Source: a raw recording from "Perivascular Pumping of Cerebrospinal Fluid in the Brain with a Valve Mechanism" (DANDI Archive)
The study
The authors imaged penetrating branches of the middle cerebral artery in living mice by two-photon microscopy, at two depths (0 and 100 µm), while stimulating the whiskers with air puffs. They ask how artery wall motion could move cerebrospinal fluid along the spaces around these vessels.

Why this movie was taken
It is one of many recordings collected to study functional hyperemia, the blood-flow response to neural activity; it was not chosen for what it shows and may be uneventful. Female C57BL/6JRj mouse 314, 87 days old, recording 1, upper plane (0 µm). One grayscale panel: FITC dye in the blood makes vessel lumens bright, so lumen width reports diameter. The round profile near the centre is the penetrating artery in cross-section; other vessels surround it. The spaces around vessels are not labelled. Protocol timing: baseline 0 to 30 s, air puffs 30 to 60 s, no stimulus 60 to 89 s. There are 178 frames, each averaging 57 raw frames (about 0.5 s), so heartbeat pulsation is not resolved. Contrast is fixed; motion and bleaching are uncorrected; comb-like edges are a scan artefact. The scale is not recorded, and the picture may be rotated or mirrored.

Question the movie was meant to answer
Does the diameter of the penetrating artery change in relation to whisker stimulation, and if so, when and by how much?

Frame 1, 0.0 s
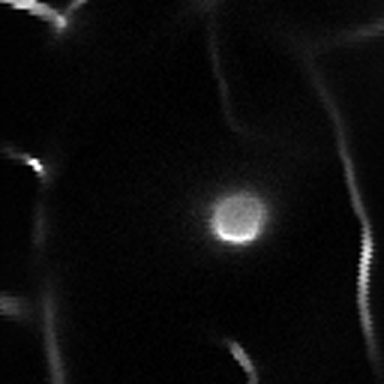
The penetrating artery carries blood from the pial surface down into the cortex, and it is at rest here, before any air puff. FITC in the plasma fills its lumen, which is nearly circular and about six times as wide as the nearest thin vessel, probably a capillary. Around the lumen lie endothelium, a ring of contractile smooth muscle, a fluid-filled perivascular space and astrocyte endfeet. All are unlabelled, so the dark surround cannot show how wide that space is. No vessel in focus runs close to the artery, consistent with the capillary-poor sleeve known around cortical arteries.

In other work, smooth muscle holds such arteries partly constricted. Whisker-driven neural activity relaxes it within a second or two through potassium, nitric oxide and other signals, and the lumen widens. Slow spontaneous vasomotion also changes diameter without a stimulus, so the 30 s baseline matters. If the wall moves outward, it could squeeze the surrounding fluid space, which is the study's interest.

One frame gives a starting diameter but not the degree of tone. The brighter crescent along one side of the lumen may be a cell-poor plasma layer or the vessel slanting through the focal plane; it is not evidence of contraction.

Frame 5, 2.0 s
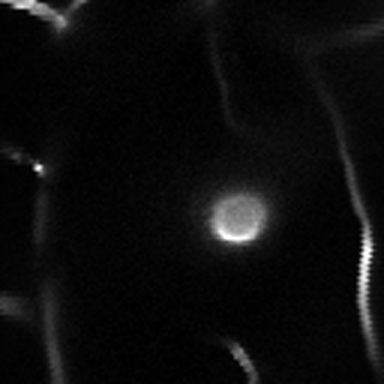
The penetrating artery holds its resting diameter over these first two seconds of baseline. Its lumen keeps the same width and near-round outline to within the blur of its edge, so its smooth muscle shows no measurable net relaxation or contraction. Two seconds is too short to rule out slow vasomotion, which in other work takes roughly ten seconds per cycle.

The clearest change is in a thin vessel away from the artery, probably a capillary. The bright plasma stretch at its bend shortens to a spot within the first half second, and the limb beside it becomes dim and patchy. Red cells exclude FITC, so they may have moved into a plasma-filled segment. Fast-flowing cells would blur into an even grey in half-second averages, so the lasting patches suggest slow or briefly stalled flow there. A slight focus shift could contribute, since some other thin vessels also dim slightly. No air puff has been given, so neither explanation involves stimulation.

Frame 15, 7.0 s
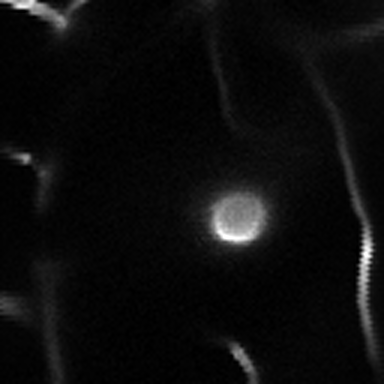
The penetrating artery keeps its resting tone through 7 s of baseline. Its mean lumen width varies by only 1 to 2%, so there is no clear vasomotion swing, although a full cycle has not been covered.

The thin vessel away from the artery keeps rearranging its contents, and two columns appear to converge on its bend. In the side limb, bright plasma brightens and its front advances toward the bend, pushing a dark stretch ahead of it while the old plasma spot at the bend fades. In the long limb, the plasma edge nearest the bend also creeps up to it. Red cells exclude FITC, so the dark stretch is probably packed red cells or a white cell. Both columns could drain through a faint, out-of-focus branch at the bend, although no cells are seen leaving there.

Between about 6 and 7 s a dark gap opens in the long limb, and the part beyond it loses about a third of its signal, with no matching change elsewhere. Red cells have probably entered that part as flow picks up there, since plasma mixed with moving cells averages to a dimmer grey. A depth shift would not produce such sharp, moving ends. Near-stalled flow in a single capillary is known to occur without stimulation.

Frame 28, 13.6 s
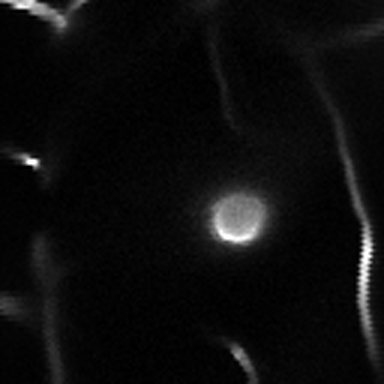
The penetrating artery still holds its resting tone: its mean lumen width stays within about 1% from 7 to 13.6 s. The baseline now covers about one typical vasomotion cycle without a clear swing.

The slow capillary keeps moving its contents. Both ends of the dark gap in the long limb shift toward the bend, by roughly half the gap's length, mostly before about 11 s, and then nearly stop. This fits a column of packed red cells or a white cell creeping along, with plasma following behind. Ahead of it, the remaining plasma in the limb fades away.

From the other side, the bright plasma in the side limb advances to the bend, driving a short dark stretch in front of it. The two limbs therefore feed toward the bend rather than one into the other, and the outlet is probably a faint branch that leaves the focal plane there. With no air puff yet and a steady artery, this is spontaneous capillary behaviour, apparently independent of arterial diameter.

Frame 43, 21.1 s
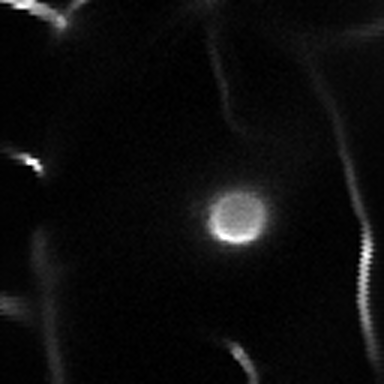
The penetrating artery dilates spontaneously before any puff. Its lumen stays steady until about 19 s, then widens by about 5% within two seconds and remains wider at 21.1 s. The increase appears along both the crescent axis and the perpendicular one, at 4 to 5% each, and is several times the variation of the preceding seconds. Smooth muscle has therefore probably relaxed around the ring, as in spontaneous vasomotion or in response to a brief movement or change of arousal, neither of which is recorded here. Neighbouring vessels keep their positions and show no matching change, so a shift of the tissue explains it poorly. Any response to the puffs must be judged against this swing.

The slow capillary's bend fills with FITC as side-limb plasma reaches it, turning its spot into a short curved segment. The dark gap in the long limb hardly moves between about 11 and 21 s, so that column is nearly stalled. The artery's dilation does not visibly start it moving within these two seconds.

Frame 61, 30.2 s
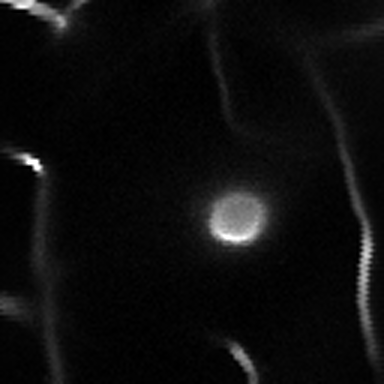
The penetrating artery regains most of its tone after its spontaneous dilation. Its lumen narrows gradually from about 22 s, reaching half-recovery near 25.7 s, and then holds about 2% wider than in the first 18 s. At 30.2 s the puffs have barely started, too early for smooth muscle to respond, so this slightly dilated state is the starting point for judging them.

The slow capillary loses its dark gap just before the puffs begin. The near end of the plasma column in the long limb advances toward the bend, mostly between about 22.6 and 27.2 s, until the gap closes. The column behind stays bright and even along its length, as cell-free plasma would, so a plasma column has probably pushed the dark column out at the bend rather than normal mixed flow resuming. The dark material is not seen leaving; it may have gone down a faint branch out of the focal plane. Neighbouring vessels barely change meanwhile, which argues against a depth shift. The advance begins a few seconds after the artery dilated, which could be a pressure effect or chance.

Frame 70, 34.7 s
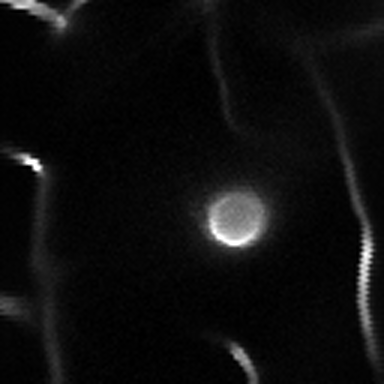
The penetrating artery dilates about three seconds into the air puffs, as functional hyperemia would predict. Its lumen holds its pre-puff size until about 32.5 s, reaches half of its rise by 33.7 s and is about 7% wider at 34.7 s. Both the crescent axis and the perpendicular axis widen by about that much, so the wall relaxes around the ring. The wall moves unevenly, however: the crescent side and the flank next to it shift outward about three times as far as the opposite walls. Nearby vessels move by less than a tenth of that range of motion, so sideways tissue drift cannot explain it.

Smooth muscle has probably relaxed as whisker-driven neural signals reached it, with blood pressure pushing the wall outward. In awake mice, such arterioles peak within the first 5 s of air-puff whisker stimulation (PMC9780254). The smaller spontaneous swing near 20 s means that one event cannot prove the cause, since the puff may also arouse or move the animal. Other vessels flicker dimmer at 32.2 and 33.2 s, which may mark such a movement, but each flicker lasts one sample while the dilation builds over several.

The slow capillary's limb stays filled with plasma up to its bend.

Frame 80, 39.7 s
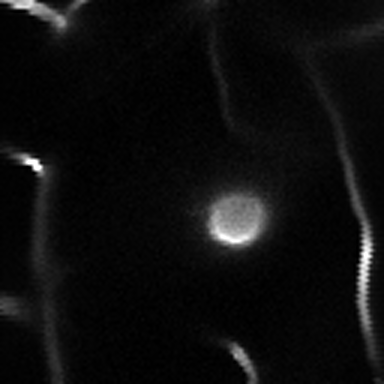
The penetrating artery peaks at about 34.7 to 35.2 s and then constricts gradually while the puffs continue. Its lumen narrows along both axes together and by 39.7 s is within about 1% of its pre-puff width. Smooth muscle has regained its tone around the ring, so this first dilation is a transient with a rise of about two seconds and a slower fall of about five. The onset of a long stimulus often evokes the strongest hyperemia, and neurons that adapt to repeated whisker deflection would weaken the drive, although neural activity is not recorded here.

A depth shift through a slanted artery is a poor explanation. The neighbouring vessels show no comparable smooth rise and fall, and their positions stay fixed while the wall retreats. If the outer boundary of the perivascular space holds still, fluid squeezed out during the dilation could return as the wall recedes; that is a guess, because the space is unlabelled.

The slow capillary's limb remains bright and continuous up to its bend.

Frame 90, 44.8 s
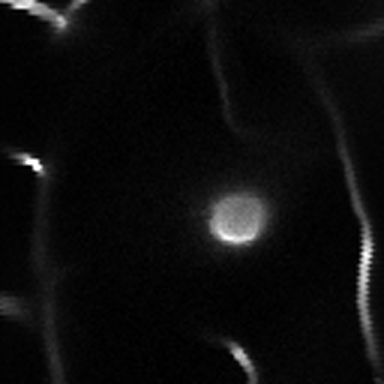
The penetrating artery keeps constricting midway through the air puffs. Its lumen narrows by a further 3% or so between 39.7 and 44.8 s, along both axes, to slightly below its width just before the puffs and close to that of the first 18 s. The dilation from puff onset has therefore fully reversed although the puffs go on. Smooth muscle has also given up the small residual widening left by the spontaneous swing near 20 s.

The slow capillary changes abruptly. The plasma in its long limb starts to dim at about 43.8 s and by 44.8 s has lost about half its signal, as far as the next junction. The part beyond that junction falls much less, so this is not a broad depth shift. Red cells have probably entered the cell-free column and now stream through, averaging to an even, dimmer grey in half-second exposures. If so, flow in this limb has picked up after a long near-stall. It happens while the artery is narrowing, so arterial dilation is not its immediate trigger.

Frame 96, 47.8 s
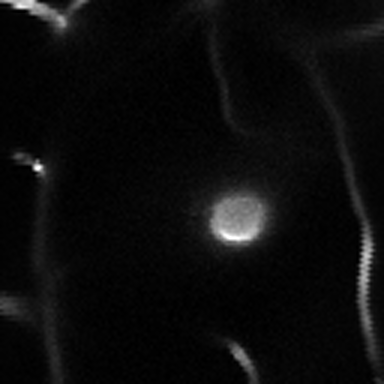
The penetrating artery rests between dilations nearly 18 s into the air puffs. Its mean lumen width settles within about 2% from 44.8 to 47.8 s and is close to that at the start of the baseline, so its smooth muscle has regained resting tone despite continued stimulation.

The slow capillary's side limb changes next. Its plasma signal fades from about 45.8 s, and by 46.8 s a dark stretch lies between a bright spot at the bend and a faint patch farther along. This arrangement hardly moves through 47.8 s. Red cells or a white cell, which exclude FITC, have probably entered that stretch and paused there. The long limb keeps the even, dimmer grey it took on at 44.8 s, as expected if plasma and separate red cells are now moving through it. The two limbs can therefore behave differently at the same moment, which argues for local cell traffic over a depth shift. Nothing in the artery changes with it.

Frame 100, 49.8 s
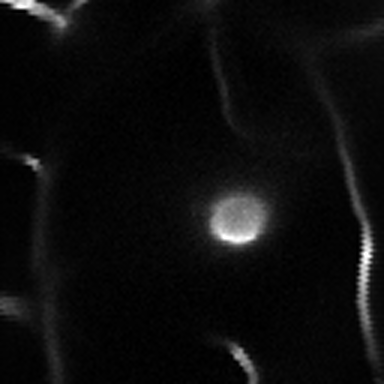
The penetrating artery stays at resting tone until about 49.3 s and may then begin to relax again almost 20 s into the puffs. Its lumen reaches its smallest width during the puffs near 48 s and is about 2% wider at 49.8 s. That is only a little above the scatter between neighbouring moments, so a second dilation is suggested but not yet established.

The slow capillary's bend changes mainly after 48.8 s. The dark stretch that had paused beside the bend for about two seconds gives way: signal bridges it at 49.3 s, and by 49.8 s a short, weaker segment lies across it while the bright spot at the bend dims and the patch farther along disappears. The cell or cells have probably moved on and others have arrived, mixing with plasma at the bend. Half-second averages do not show which way they went. The long limb keeps its even grey, so the change is local to the bend and side limb.

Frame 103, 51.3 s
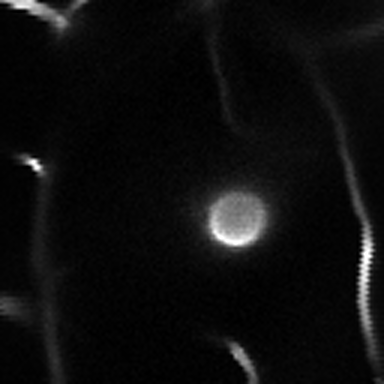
The penetrating artery dilates a second time, about 20 s after the puffs began. Its lumen widens by about 8% between 49.8 and 51.3 s, a little at each step, and is about 10% wider than at its minimum near 48 s. Both the crescent axis and the perpendicular axis grow, and walls on all sides move outward, so smooth muscle is relaxing around the ring. The crescent also sharpens and spreads along the wall, which could reflect a wider cell-poor plasma layer or simply a clearer edge.

In awake mice, arteriole responses to 30 s of whisker stimulation have an early and a late phase, and smooth-muscle calcium drops a second time between 20 and 30 s (PMC9780254). The timing here is similar, but a spontaneous swing or an arousal response to the puffs could look the same. A sideways shift is excluded by the steady neighbours, and a small depth shift would not readily enlarge every diameter smoothly over several steps.

The slow capillary's bend brightens again over the same 1.5 s. It changed just as fast before the artery widened, so no link to the dilation is established.

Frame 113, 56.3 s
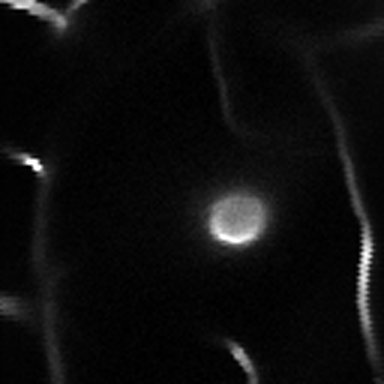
The penetrating artery completes its second dilation and begins to recover while the puffs continue. Its lumen peaks at about 51.8 to 52.8 s, about 12% wider than in the trough near 48 s, then narrows along both axes, reaching half-recovery by 55.8 s. At 56.3 s it is about 6% below its peak. The course repeats the first dilation, with a rise of about two seconds and a slower return, so smooth muscle relaxes and recontracts in pulses instead of holding one plateau.

A 12% wider lumen has about 25% more area. If the outer boundary held still, that much lumen growth would come out of the surrounding fluid space, so movements of this size are relevant to the study's question. The space itself is unlabelled, and surrounding tissue can also yield.

The slow capillary's bend flickers between bright plasma and a dimmer, mixed signal from one half-second to the next until about 54 s, then stays mostly bright to 56.3 s. Red cells and plasma are probably passing in bursts. The long limb keeps its even grey.

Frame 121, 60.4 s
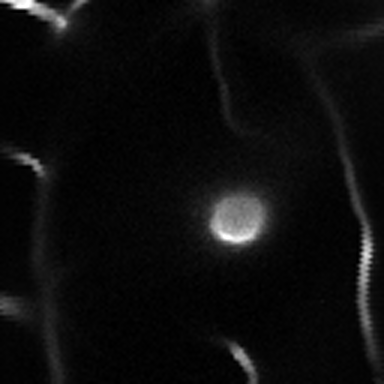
The penetrating artery finishes recovering from its second dilation as the air puffs end. Its lumen narrows by another 3 to 4% along both axes from 56.3 s, mostly before 59 s, and at 60.4 s it is back at about its width in the first seconds of baseline. Its smooth muscle therefore regained full tone while stimulation was still on. Only about 0.4 s has passed since the puffs ended, too soon to judge any response to their stopping.

The slow capillary keeps changing within single half-seconds. Its bright plasma at the bend shrinks to a spot at 57.9 s and extends again by 58.4 s. Between 59.9 and 60.4 s it drops to an even, moderate grey that runs continuously through the bend into the side limb. Red cells have probably entered and mixed with plasma, as expected if they stream through and blur together. One half-second average cannot show whether that flow lasts. The long limb stays an even grey throughout, and the artery's slow narrowing does not match these abrupt changes.

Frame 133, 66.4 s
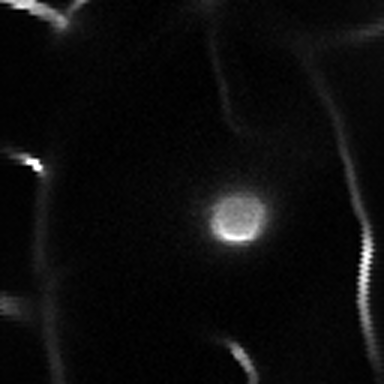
The penetrating artery keeps its tone for the first six seconds after the puffs stop. Its mean lumen width varies by about 1 to 2% and stays close to that of the first seconds of baseline, with the crescent on the same side. Smooth muscle therefore shows neither a delayed relaxation nor a clear constriction below rest, which sometimes follows hyperemia in other work.

The slow capillary does not keep the even grey of 60.4 s. Bright plasma is back at the bend by 60.9 s, gives way to grey once more at 61.4 s and returns by 61.9 s. It then stays mostly bright, except for a dip at about 64.4 to 64.9 s, when the bend falls to about a quarter of its plasma signal for half a second. Red cells have probably crossed the bend each time, between longer periods with plasma there, so cell traffic looks intermittent. The artery is steady and most neighbouring vessels barely change, which makes a broad depth shift a weak explanation, though a local focus change at the bend could contribute.

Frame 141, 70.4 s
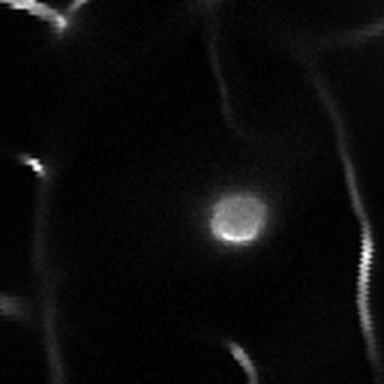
The penetrating artery still holds its tone ten seconds after the puffs end. Its width along both axes stays within edge blur and the cross-section remains slightly flattened, so smooth muscle produces neither a measurable late dilation nor a post-stimulus constriction. The slightly patchier crescent at 70.4 s does not come with any clear wall movement.

The slow capillary keeps bright plasma at its bend until about 69.9 s. Within the next half second that signal weakens and shortens, and the side limb nearly disappears. Red cells have possibly entered the side limb and displaced plasma, which would fit the stop-and-go flow I inferred at 66.4 s. However, the faint tail of the short vessel on the artery's crescent side fades at the same moment, and the upper part of the long vessel dims slightly. A small depth shift is therefore at least as likely, and this one drop does not show whether cells moved. Neither reading requires a change in arterial supply.

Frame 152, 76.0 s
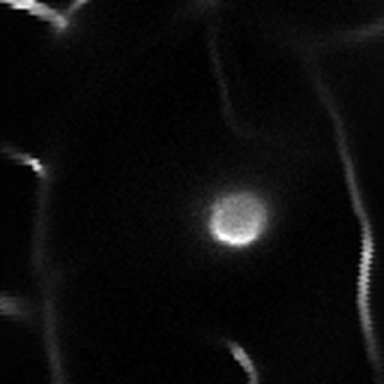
The penetrating artery starts to dilate again about 15 s after the puffs end. Its lumen stays at resting width until about 74.5 s, then widens by about 5% by 76.0 s, a little at each step. The crescent axis grows by about 6% and the perpendicular axis by about 5%, with the crescent-side wall moving farthest. Smooth muscle is probably relaxing, either in spontaneous vasomotion or after an unrecorded movement or arousal. Like the swing near 20 s, it comes without puffs, so this artery can also dilate on its own. The two larger dilations during the puffs must be judged against that.

The slow capillary's bend dims at 70.9 to 71.4 s, is bright again by 71.9 s and then varies from one half-second to the next as signal spreads into the side limb and retreats. Plasma and red cells are probably still passing in bursts, and this began before the artery widened.

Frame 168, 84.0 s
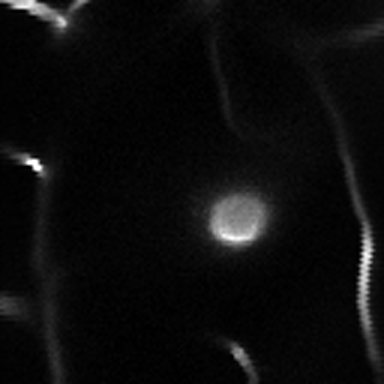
The penetrating artery peaks and then slowly regains its tone, about 17 to 24 s after the puffs ended. Its lumen reaches its widest at 76.5 to 78.0 s, nearly 7% above the width before this swing, and returns along both axes to about resting width by 84.0 s, with half of the fall by about 82 s. Smooth muscle recontracts around the ring at a pace slower than the relaxation, as in the earlier dilations. Swings without puffs, here and near 20 s, reach about 5 to 7%; the two during the puffs reach about 7 and 12%. Spontaneous and stimulated dilations therefore overlap in size, and size alone does not tell them apart.

The slow capillary's bend is bright by 77.0 s, dims at 79.5 to 80.0 s and is mostly bright again from 80.5 s. Plasma and red cells are probably still alternating there. The dip falls within the artery's narrowing but reverses while narrowing continues, so arterial diameter does not simply set it.

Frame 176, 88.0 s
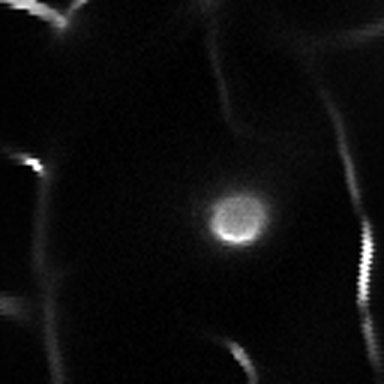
The penetrating artery ends the recording near its resting tone. Its mean lumen width stays within about 1% from 84.0 to 88.0 s and is close to that of the first seconds, so no new swing begins. Smooth muscle has recovered from each dilation, both those during the puffs and those without them, and leaves no lasting change in diameter.

The long vessel across from the artery changes abruptly instead. Its signal runs smoothly through the kink, becoming brighter at 87.5 s. By 88.0 s one stretch is brighter still and ends sharply at darker gaps on both sides. Red cells have probably slowed or bunched there, leaving a plasma pocket between them, though a single half-second average cannot show a stall. A depth shift alone would hardly make such sharp ends.

The slow capillary keeps bright plasma at its bend throughout.

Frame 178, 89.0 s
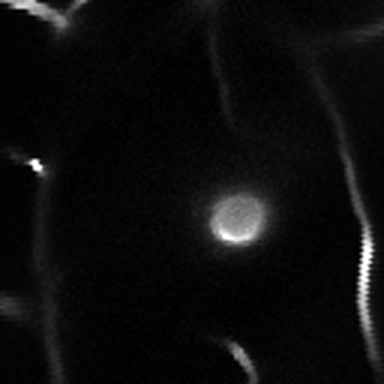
The long vessel across from the artery returns to smooth flow within a second. At 88.5 s both dark gaps have partly refilled, and by 89.0 s FITC signal again runs continuously through the kink. Red cells probably bunched or paused there for no more than about a second, then moved on and blurred with plasma. The short duration supports a passing cell event over a lasting stall, though cell movement itself is not resolved.

The slow capillary draws its bright plasma back to a spot at the bend by 88.5 s, leaving only a faint patch in the side limb. Red cells have probably entered that limb again, continuing its stop-and-go filling, although a local focus change is possible.

The penetrating artery shows no measurable net change in tone. Its width stays within 1% and matches the first seconds of baseline, so the recording ends with its smooth muscle at about the tone it started with.

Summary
The penetrating artery delivers blood from the surface into cortex. Its smooth muscle sets lumen width, and neural signals can relax that muscle; wall motion could then displace surrounding fluid, which is unlabelled here. The artery dilated four times, each time along both axes, with a rise of about two seconds and a slower return. A spontaneous swing of about 5% began near 19 s. Two larger dilations came during the puffs: about 7%, peaking near 35 s, and about 12% above the preceding trough, peaking near 52 s. A further swing of nearly 7% peaked at 76.5 to 78 s, after stimulation. Resting width was regained between them and at the end.

A thin vessel, probably a capillary, behaved independently. Columns of plasma and dark, cell-filled stretches crept toward its bend during baseline, and a dark gap closed between 22.6 and 27.2 s. At about 44.8 s its long limb dimmed to half within a second and stayed so, probably because red cells began streaming through. Its bend then alternated between plasma and cells. Near 88.0 s another vessel briefly showed dark gaps, gone by 89.0 s.

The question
Yes, the diameter changes during stimulation. The lumen begins to widen about 3 s after puff onset and is about 7% wider than just before the puffs at 34.7 s. It is back near that width by about 40 s, then widens again from about 49.5 s, peaking about 8% above its pre-puff width (12% above the trough) near 52 s. It recovers before the puffs end, so the response is two transients, not a plateau, and there is no post-puff undershoot. This movie alone cannot prove the cause, because swings of 5 to 7% also occur without puffs. Another recording of the same artery (rec_16006618) makes it convincing: its baseline is steady within about 2%, and it dilates by about 11% at nearly the same times, near 35 and 51 to 53 s. Three recordings from two other mice also dilate soon after puff onset, peaking at about 34 to 37 s. A deeper recording of this mouse rises by only about 2%. Whether the drive is whisker-evoked neural activity, arousal or movement is not recorded.

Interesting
1. The artery dilated twice during one continuous puff period. In awake mice, 30 s of whisker stimulation gives early and late phases, the late one amplified by astrocyte calcium (PMC9780254); a second burst of arousal or movement is a rival. The two dilations are clear; the cause is not. Record whisking, running and astrocyte calcium together.

2. The wall moved unevenly: during the first puff dilation, the crescent side and one flank moved about three times as far as the opposite walls. The perivascular fluid may be squeezed more on one side. In simulations, hyperemic dilation drives fluid exchange but little directional flow (PMC7441569). Moderate confidence, because a slanted artery could add to the asymmetry. Label the perivascular space and endfeet in rapid volumes.

3. The slow capillary was nearly stalled for much of the first 44 s, and its flow seemed to pick up while the artery was narrowing. A cell plug or the pressure balance between its branches may control it more than arterial diameter. Fairly sure about the changing contents, less about the cause. Label leukocytes and red cells, and use fast line scans with a depth stack.

